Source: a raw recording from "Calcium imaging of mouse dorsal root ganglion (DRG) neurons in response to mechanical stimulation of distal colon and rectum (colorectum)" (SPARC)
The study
The authors image whole ganglia still connected to the colorectum, ex vivo in warm Krebs solution, to characterise how colorectal sensory neurons respond to mechanical stimuli (distension, mucosal shear) and then to chemical ones (acidic hypertonic solution, inflammatory soup), and where those neurons lie among the ganglia.

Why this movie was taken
It is one of many recordings made across mice, ganglia and stimuli, not chosen for what it shows. T12 ganglion, female, 16.7 weeks, saline group. VGLUT2 sensory neurons express GCaMP6f (brighter when calcium rises); widefield. Stimulus, read from the file name: fluid flow along the colorectal lining; onset not recorded. "lyr2" may mean a second focal layer (unsure). Only a small share of a ganglion's neurons serve the colon. Top: fluorescence as deposited, reduced in size. Bottom: same field, aligned, rise over baseline relative to surroundings (black none, white 4%), lightly smoothed; it hides field-wide changes, and movement, focus shifts or debris can light it up. Rings or crescents there are probably dust. 175 frames, 0 to 34.8 s, one kept in 12 of 2100, so brief events can be missed. Scale not recorded.

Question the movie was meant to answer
Do any neurons in this ganglion change their calcium signal during mucosal shear of the colorectum, and if so which and when?

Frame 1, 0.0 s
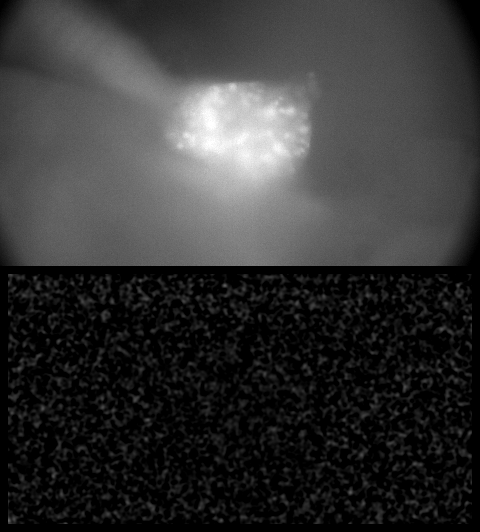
The T12 ganglion holds the cell bodies of sensory neurons, each sending one axon branch to the periphery and another into the spinal cord. In mice, some thoracolumbar neurons reach the colorectum through the splanchnic nerves. When fluid shears the lining, mucosal endings could be deformed directly, or excited by transmitter from epithelial cells such as serotonin. Spikes then travel to the ganglion, and those that invade the soma open voltage-gated calcium channels. GCaMP6f in the VGLUT2 neurons reports that calcium entry; in mouse lumbosacral ganglia imaged in a similar way, each spike added over 3% to a soma's fluorescence, which usually recovered within 1 to 2 s (PMC6513768). The experiment asks which few somata brighten during flow.

At this moment the ganglion shows no detectable focal activity: the rise-over-baseline view has only fine, field-wide grain, no stronger over the ganglion than over the surrounding tissue. The packed somata already glow, with single round cells clearest along the ganglion's edges and a haze from deeper cells between them. That unevenness probably reflects reporter level, depth and resting calcium, so a bright cell is not necessarily a firing one. The dim band leaving one end is probably a nerve or root. Whether flow has begun cannot be told, and a cell steadily active throughout could be hidden in its own baseline.

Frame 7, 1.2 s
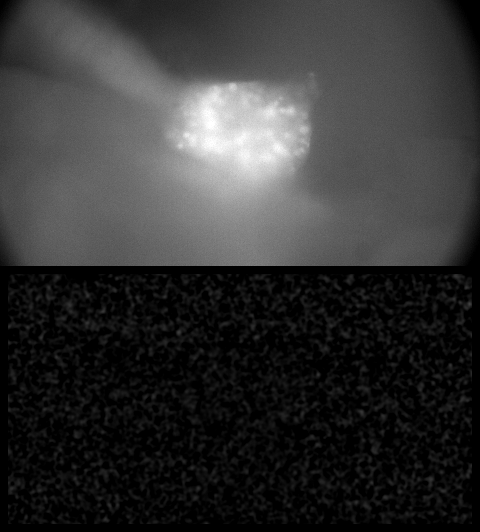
The ganglion's neurons stay quiet through this first 1.2 s: no soma rises above its surroundings in any frame, and the faint grain over the ganglion remains no stronger than over the tissue beside it. The same edge cells keep their brightness and position, which fits the earlier view that their glow reflects reporter level, depth and resting calcium rather than new firing.

Silence this early has several possible causes that the frames cannot separate. Flow may not have started, its endings may not have reached threshold, or no shear-sensitive colonic neuron may lie in this focal layer. The last is quite likely at T12: in mouse splanchnic recordings only about 4% of mechanosensitive colonic afferents were mucosal, and mucosal endings are generally silent at rest (PMC6288476), so a quiet ganglion is expected without a stimulus. Single spikes should be visible in a well-focused soma if they match the size reported in similar ganglia, but the haze of widefield light could hide them in deeper cells. This stretch is therefore a usable quiet reference, but not evidence that shear is ineffective.

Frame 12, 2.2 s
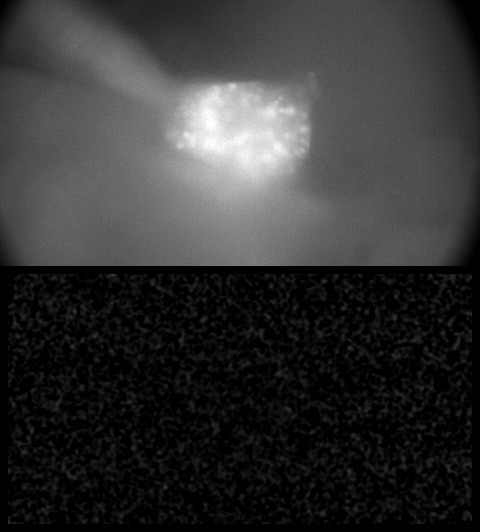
Most of the ganglion's neurons remain quiet from 1.2 to 2.2 s: no resolved edge cell brightens and holds its signal, and most of the grain reshuffles each time, as detection noise does. The exception is only just starting. At 2.0 and 2.2 s a faint patch, about 0.4 and then 0.7% above its surroundings, appears at the ganglion's hazy margin, nearer the end where the nerve leaves. Two frames cannot yet separate weak calcium entry in an out-of-focus soma from noise or a slight change of focus.

The silence elsewhere is informative. Frames are kept every 0.2 s, and somatic GCaMP6f in similar ganglia takes 1 to 2 s to recover after a spike (PMC6513768), so even a short burst in a well-focused soma should span several frames. Firing that began in this interval is therefore unlikely among the clearly resolved edge cells, though deeper cells diluted by haze could be missed. With flow onset unknown, the silence still cannot separate an absent stimulus from neurons that do not respond to it.

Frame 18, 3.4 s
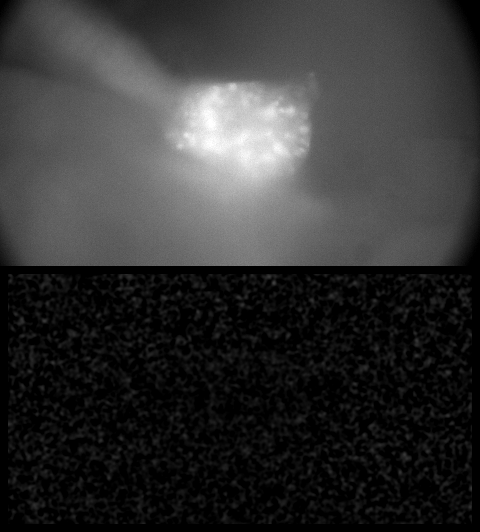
One soma-sized spot at the ganglion's hazy margin shows a weak rise between 2.2 and 3.4 s, about 0.5 to 0.7% above its surroundings and so well below the size reported for a single spike in a focused soma. Because it stays at one place for over a second, it is unlikely to be random grain. Weak calcium entry in a neuron slightly out of focus would look like this, its signal diluted by haze, but a small local focus change is not excluded. The resolved edge cells keep their brightness.

A very faint, elongated smear also appears along the ganglion's straight border opposite its hazy side from about 2.8 to 3.2 s, and has nearly gone by 3.4 s. Its shape argues against one firing neuron, which should light up a compact patch. A slight local shift or tilt of the tissue fits better, because small movement changes brightness most where the bright ganglion meets dark surroundings. The marginal patch began before the smear, so the smear's movement does not simply explain it. Neither can serve as a marker of stimulus onset.

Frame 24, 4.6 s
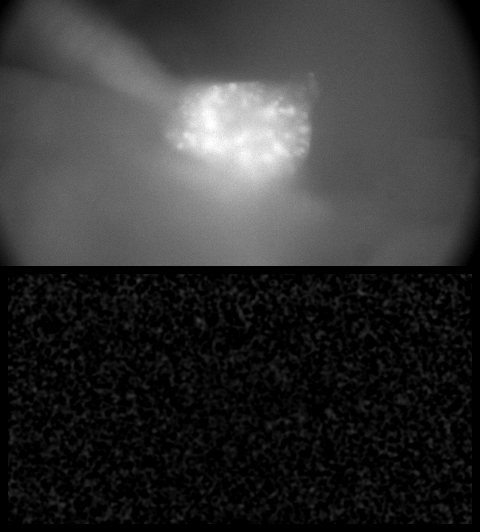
The weak rise at the ganglion's hazy margin fades between 3.4 and 4.6 s: it is still about 0.4% above its surroundings on average, flickers near the noise, and by 4.6 s is only about half of what it was. If it came from a neuron, that cell has probably stopped firing and is clearing its calcium. The resolved edge cells keep their brightness and position, and no other soma rises above the grain.

The faint border smear does not return, which fits a small, passing movement of the tissue there. If flow is already running, any other colonic neurons in this layer are either not being driven to spike or lie too deep for their calcium to show through the haze. If it has not begun, a brief weak rise like this one would be ongoing activity or a small focus change rather than a response. Ongoing bursting appears absent or rare among the clearly visible cells, and a later cell-sized rise that persists would stand out against them.

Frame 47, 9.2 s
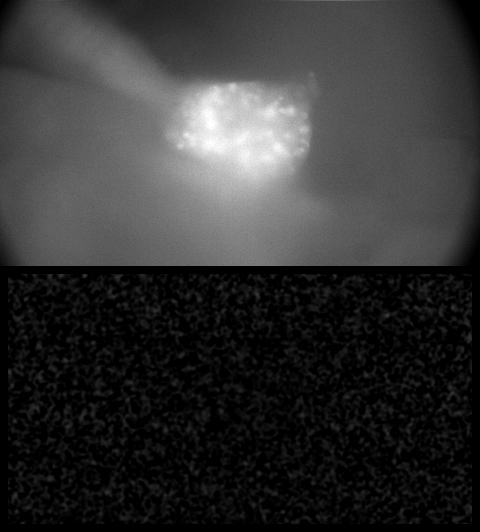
The ganglion's neurons stay quiet from 4.6 to 9.2 s. The spot at the hazy margin is back at its baseline by 5 s and stays there, so whatever raised it lasted only about 3 s in all. No other soma rises above the grain and holds its signal, the edge cells keep their pattern of brightness, and the border smear does not return.

This quiet speaks to both lasting and short responses. Mouse colonic mucosal afferents answer light stroking with a brief burst (PMC6288476), and in similar ganglia somatic GCaMP6f needs 1 to 2 s to recover after each spike (PMC6513768), so a burst of the usual size in a well-focused soma should have left several bright frames. None of the clearly resolved cells shows that. The quiet therefore argues against a strong response in the well-focused cells, brief or sustained, but cannot show whether flow is absent, below threshold, or exciting neurons elsewhere.

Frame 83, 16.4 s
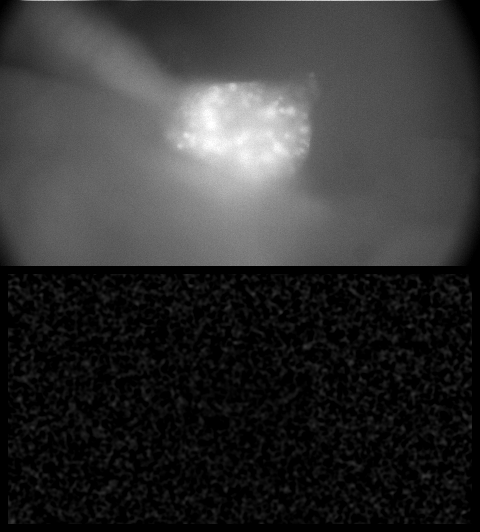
The ganglion's neurons stay quiet to 16.4 s: no soma rises above the grain and holds its signal, and the spot at the hazy margin stays at baseline apart from flickers of about half a second that are no larger than noise elsewhere. The resolved edge cells have the same relative brightness as at 9.2 s, so no slow, lasting calcium build-up has developed in them either.

This extends the case against sustained firing to a slower kind of response. If flow released serotonin or another epithelial transmitter, excitation might build over seconds rather than follow the first deformation, but no visible cell shows such a delayed rise. The likeliest reading is still that few or no neurons in this layer are shear-sensitive colonic afferents, or that flow has not yet begun. Firing in deeper cells blurred by haze remains possible.

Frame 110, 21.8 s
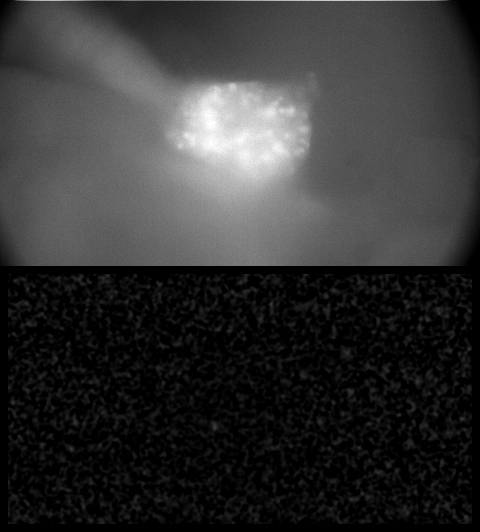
One probable neuron begins a weak, lasting calcium rise while the rest of the ganglion stays quiet from 16.4 to 21.8 s. At the hazy margin, nearer the end where the nerve leaves, a compact patch about the size of a soma climbs out of the grain between about 18.5 and 20 s and then holds at roughly 0.8% above its surroundings. This is the place that rose faintly at 2 to 5 s, and grain should not favour one position twice.

Repeated firing in a neuron slightly out of focus fits, with each spike's calcium adding to the last before it clears and the signal diluted by haze from its neighbours. The rise is present in the raw fluorescence, though too small to see by eye against the glow. A similar faint patch outside the ganglion near 21.8 s lasts under a second and behaves like noise. A very local focus change or debris is still possible, and with flow onset unknown the rise cannot be tied to shear. The resolved edge cells show no lasting calcium rise.

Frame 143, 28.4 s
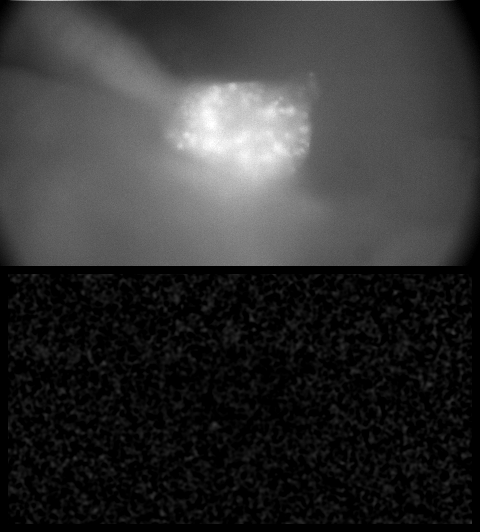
The neuron at the hazy margin keeps its calcium raised from 21.8 to 28.4 s, if it is a neuron. Its soma-sized patch stays in one place throughout, reaching about 1.1% above its surroundings between roughly 23.5 and 26 s and settling near 0.8% afterwards. The flicker from frame to frame is no greater than the grain at other places in the ganglion, so it gives no evidence of separate bursts. A plateau lasting many times longer than GCaMP6f takes to recover points to continued firing rather than slow clearance after one burst, and haze would dilute the signal.

Movement is the main rival. From about 24.4 to 25.4 s a smear returns along the opposite straight border, now with a dark band beside it, as expected when tissue shifts rather than fires. The patch is just as bright before that smear and persists after it, and the ganglion as a whole barely moves, so this shift cannot explain it; a very local focus change or debris could. The resolved edge cells remain quiet, and with no known onset the patch cannot be assigned to shear.

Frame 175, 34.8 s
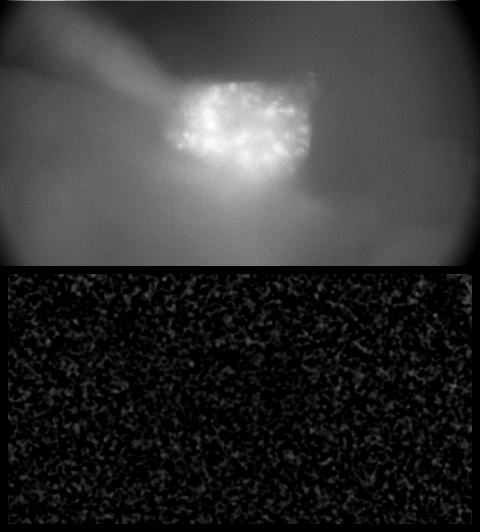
The probable neuron at the hazy margin winds down. Its soma-sized patch holds at about 0.8% above its surroundings until about 31.4 s, drops to roughly half within about a second, and leaves only traces that sink into the grain by about 34 s. A soma clearing calcium after its firing stops or slows would fade at about this speed, since GCaMP6f in similar ganglia recovers in 1 to 2 s (PMC6513768), but a local focus change reversing or debris drifting off would look alike. The coarser grain at 34.8 s spans tissue outside the ganglion too, so it is noise rather than firing.

No other soma shows a lasting rise, and the resolved edge cells end with the pattern they had at the start. The recording therefore gives no proven shear response: one weak but continuous candidate from about 19 to 31.5 s, after a fainter rise at 2 to 5 s, without a known flow onset to tie either to. Mucosal afferents are rare among mouse splanchnic colonic afferents (PMC6288476), so few responders are expected here. Activity blurred by haze, or flow too weak to excite the endings, cannot be excluded.

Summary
The T12 ganglion holds sensory cell bodies, a small share of which serve the colorectum. Flow over the lining could deform mucosal endings or release epithelial transmitter; spikes invading the soma would then admit calcium, reported by GCaMP6f. Most somata showed no detectable change. One soma-sized spot at the hazy margin did: it rose faintly, about 0.5% above its surroundings, from 2 to about 5 s, returned to baseline, then rose again between about 18.5 and 20 s. It held near 0.8%, reached about 1.1% at 23.5 to 26 s, and fell from about 31.5 s, with traces to about 34 s.

The second rise was continuous; its flicker matched the noise elsewhere. If neuronal, it suggests prolonged firing in one slightly out-of-focus cell. Faint smears along the straight border at 2.8 to 3.2 s and 24.4 to 25.4 s probably reflect local tissue movement. The well-focused edge cells kept their brightness pattern throughout.

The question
Partly answered. One position changed, weakly at 2 to 5 s and clearly from about 19 to 31.5 s. The rise is present in the raw fluorescence, and its fixed place, soma size and duration make random noise unlikely. It is probably one active neuron, but a very local focus change or debris is not excluded. The border movement does not account for it, since the rise starts earlier and outlasts it, and the ganglion as a whole stays still.

Without a flow onset it cannot be called a shear response. Other recordings of this ganglion add caution: single soma-sized spots at other positions also rise or decay over 10 s or more, one of them already high at the start of a probable distension recording, so such slow signals are not specific to shear. No other neuron changed convincingly. A spike of the size reported in similar ganglia, over 3% (PMC6513768), would probably have shown in a focused soma; deep or weak activity may have been missed.

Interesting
1. The candidate's calcium stayed on a plateau for about 12 s, then fell by half within about a second. GCaMP6f in similar ganglia recovers in 1 to 2 s (PMC6513768), so this fits continued firing better than slow clearance. It also differs from the brief burst usual for mucosal afferents (PMC6288476), so it could be a slowly adapting afferent, slow excitation by a transmitter such as serotonin, or ongoing activity unrelated to flow. Confidence is moderate that it is a cell, low that it is shear-driven. Tests: extract its trace from all 2100 frames, refocus on it, repeat timed flow, and block spikes with tetrodotoxin plus lidocaine, or serotonin receptors with antagonists.

2. Few responders is what T12 anatomy predicts. In mouse splanchnic recordings mucosal afferents were only about 4% of mechanosensitive colonic afferents, and the muscular-mucosal class was found only in the pelvic nerve (PMC6288476). The clear edge cells also showed no activity, suggesting low resting excitability or mostly non-colonic targets, though a weak indicator response could look the same. Confidence is moderate. Tests: stimulate the nerve electrically or add potassium at the end, label colonic cells by retrograde tracing, and compare with lumbosacral ganglia.

3. Somata differ widely and stably in resting fluorescence. This could reflect reporter level, depth or resting calcium. The stability is clear, the cause is not. Tests: use a calcium-insensitive reference fluorophore, or calibrate with ionomycin and calcium chelation.

